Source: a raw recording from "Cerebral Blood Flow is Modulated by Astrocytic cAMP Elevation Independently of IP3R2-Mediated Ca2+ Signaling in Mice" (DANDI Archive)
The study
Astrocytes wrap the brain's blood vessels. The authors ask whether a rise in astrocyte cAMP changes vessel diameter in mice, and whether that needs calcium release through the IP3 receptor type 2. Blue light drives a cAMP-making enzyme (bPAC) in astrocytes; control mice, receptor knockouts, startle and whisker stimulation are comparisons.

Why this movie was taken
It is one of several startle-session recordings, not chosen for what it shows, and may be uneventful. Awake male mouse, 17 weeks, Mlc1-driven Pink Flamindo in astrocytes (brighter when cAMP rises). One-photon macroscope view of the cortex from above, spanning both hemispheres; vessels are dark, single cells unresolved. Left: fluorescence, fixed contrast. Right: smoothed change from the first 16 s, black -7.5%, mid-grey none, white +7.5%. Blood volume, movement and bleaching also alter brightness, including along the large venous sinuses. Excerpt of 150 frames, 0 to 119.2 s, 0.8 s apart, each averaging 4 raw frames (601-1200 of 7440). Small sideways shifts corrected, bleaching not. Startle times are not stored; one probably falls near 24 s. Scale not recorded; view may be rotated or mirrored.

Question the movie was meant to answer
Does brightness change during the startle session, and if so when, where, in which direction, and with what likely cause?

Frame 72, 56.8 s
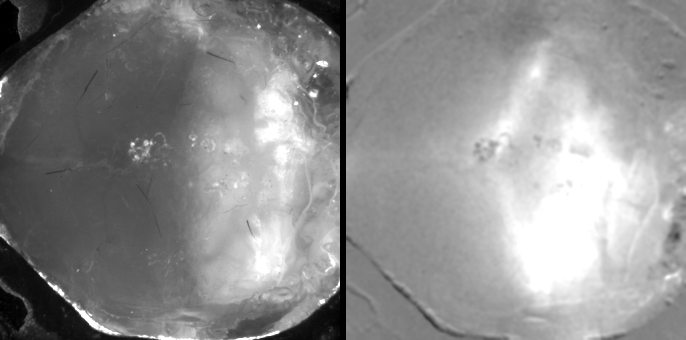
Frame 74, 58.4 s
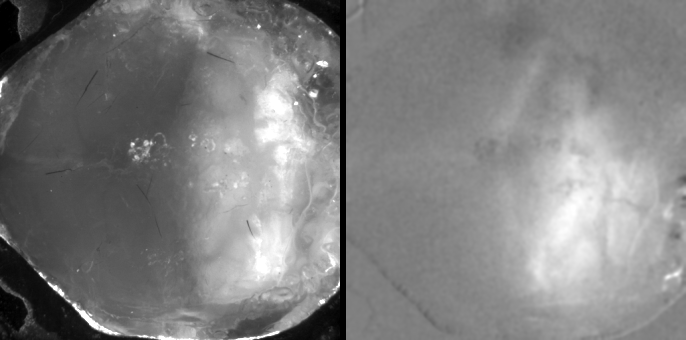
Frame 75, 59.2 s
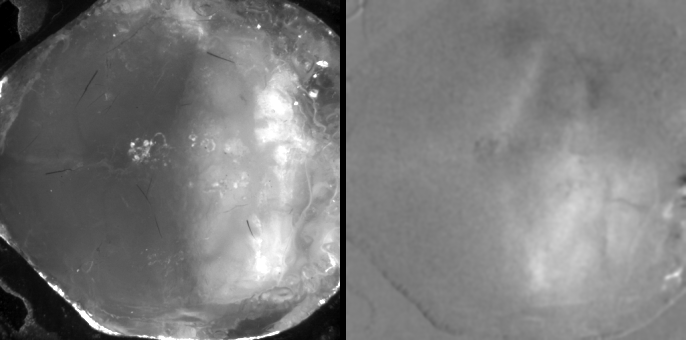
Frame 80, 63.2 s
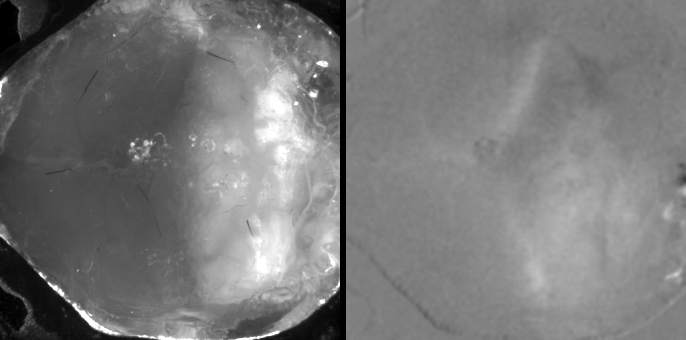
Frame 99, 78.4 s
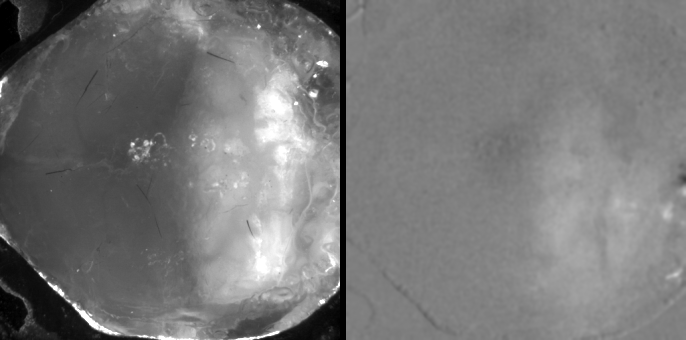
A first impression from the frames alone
One surface vessel seems to reverse sign: dark at about 57-61 s, then locally bright from about 71 s to the end. Seen: a dark branch crosses this tissue by 56.8 s and is clear at 58.4-60.8 s. From 71.2 s a small bright focus with a faint bright line lies on nearly the same course and persists to 119.2 s. The notes describe only the dark phase. Inference: the vessel may have dilated with the movement and then stayed narrower than at rest, a local post-dilation constriction lasting over 45 s. That would be a vascular cause for part of the posterior plateau. Alternative: the tissue did not resettle after 55.2 s, since the line points toward the lastingly changed spots at the rim.

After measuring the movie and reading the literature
Brain surface vessel darkens, then brightens, against surroundings
Around a sudden movement one thin vessel on a mouse's brain surface looked darker against its surroundings for about five seconds and then slightly brighter than at rest against them for about twenty seconds, perhaps because it held first more and then less blood; parts of a vessel tree in one other mouse did the same, faster.

The deciding tests for cause (a blood reference, vessel width, startle times) cannot be run here. What follows rests on one vessel and one movement in this movie, plus part of a vessel tree in one other mouse.

The first reader saw a surface branch dark around a movement and later bright. In the pixels this is half right. Measured against tissue on both sides, the branch core falls to -0.96% at 58-61 s, crosses zero at about 64-66 s, peaks at +0.55% at 74-78 s and fades by 95-103 s, with frame SD 0.06%. These are relative values: everything brightened, and the vessel never fell below its own resting brightness. The bright line is centred on the dark one and equally wide at its peak. None of 3,811 shifted placements was as bright, nor any of 1,500 allowed their best time window.

What persists to the end is mostly beside the branch: a focus and a diffuse band, next to a flat dark streak already visible at rest. The symmetric line is zero at 103-119 s, when the one-sided part is greatest. So the reversal lasts about 20 s, not over 45 s, and only in the middle of the branch. Only 1 of 7 dark tiles in this movie clearly reverses.

Shift of the whole field is at most 0.03 px; about 0.5 px is needed. The rim spots stepped at 55-57 s and then stayed flat, while the line built up 10-20 s later. Quantisation and frame averaging cannot make such a line, but the choice of 0-16 s as rest affects its sign: relative to 39-53 s it is +0.37.

In rec_16130208, 8 of 25 dark tiles later turn bright, against 2.5% of shifted tiles; 17 do not. Two of three retraced limbs reverse on the same axis, one is offset by 3 px. Three other startle movies had no usable dark vessel, and the calcium control was uninformative.

The best reading, at about 0.6, is haemodynamic: relatively more, then less, blood. Against it, the line follows surrounding brightness after 65 s (r = 0.61), so cAMP in astrocyte endfeet remains possible. Diameter and artery identity are inferred. The vessel does not explain the posterior plateau, which outlasts it.

Post-stimulus undershoot of cortical blood volume is known (PMC12604857). The source paper could not be opened. This is a further example of a familiar response, and a caution that vessels may brighten for 10-20 s in one-colour cAMP imaging for reasons other than cAMP.

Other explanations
1) Astrocyte cAMP (or other indicator change) along the vessel in the bright phase, about 0.25: time scale fits, r = 0.61 with flank brightness after 65 s, one channel cannot separate it. Against: flanks stay near +2.0 to +2.4% over 65-94 s while the line goes 0.10, 0.56, 0.16; in 208 the pixels that darkened swing to +3% within about 10 s where the resting vessel is darkest.
2) Tissue not resettled or sideways shift, about 0.08 for the 69-89 s line: rim spots step at 55-57 s and are flat from about 65 s, but the line peaks at 77 s. Movement of the vessel alone by about 0.5 px is not strictly excluded; the profile at 74-78 s is mainly but not wholly symmetric (0.56 versus 0.27), and by 79-86 s the two are similar (0.40, 0.48). For the off-branch lasting focus, non-resettlement or another local change stays open (about 0.5).
3) Focus change, about 0.03: fitted local contrast change -0.6%, against about a third on the branch. A 0.8 px blur gives +0.38 but the opposite antisymmetric sign.
4) Noise, averaging or 8-bit display, below 0.03. One grey level is about 0.55% and pixel temporal noise 0.81 levels, so quantisation is dithered and averages out over the line; no repeated frames. Averaging 4 raw frames cannot make a 20 s coaxial line. Excerpting matters: 'brighter than at rest' depends on the first 16 s as rest, and earlier frames were not seen.

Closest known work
PMC12604857 (opened at passages), nearest: brief whisker stimulation in mouse somatosensory cortex raises blood volume, then an undershoot at 2-4 s (-2.2 uM HbT), lost after ablation of type-I nNOS neurons; NPY suggested. Same: rise then below-rest blood volume. Left as new: movement/startle setting, single vessel, about 10-20 s, seen in a one-colour cAMP recording; blood volume not measured here.
PMC11931294 (opened at passages): locomotion raises HbT, driven by pial arteries, with early decrease in draining and meningeal veins. The passages read do not describe a late arterial fall below rest.
PMC4933561 (abstract only): NPY-Y1 as a constrictor. PMC4181491 (abstract only): dural vessels constrict during locomotion.

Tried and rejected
Persistence to 119 s on the same line. Vessel as cause of the posterior plateau (timing). Absolute darkening below rest. Simple dilution by brightening tissue as cause of the dark phase. Rigid shift or contrast change for the 69-89 s line. In 208 a first kymograph showed a 3-px offset; retracing gave coaxial reversal in 2 of 3 limbs, offset in the third. In 208, paired dark-bright edges near x 228-238 lasting to about 83 s show what displacement looks like. The calcium control as a test of the cAMP rival: uninformative.

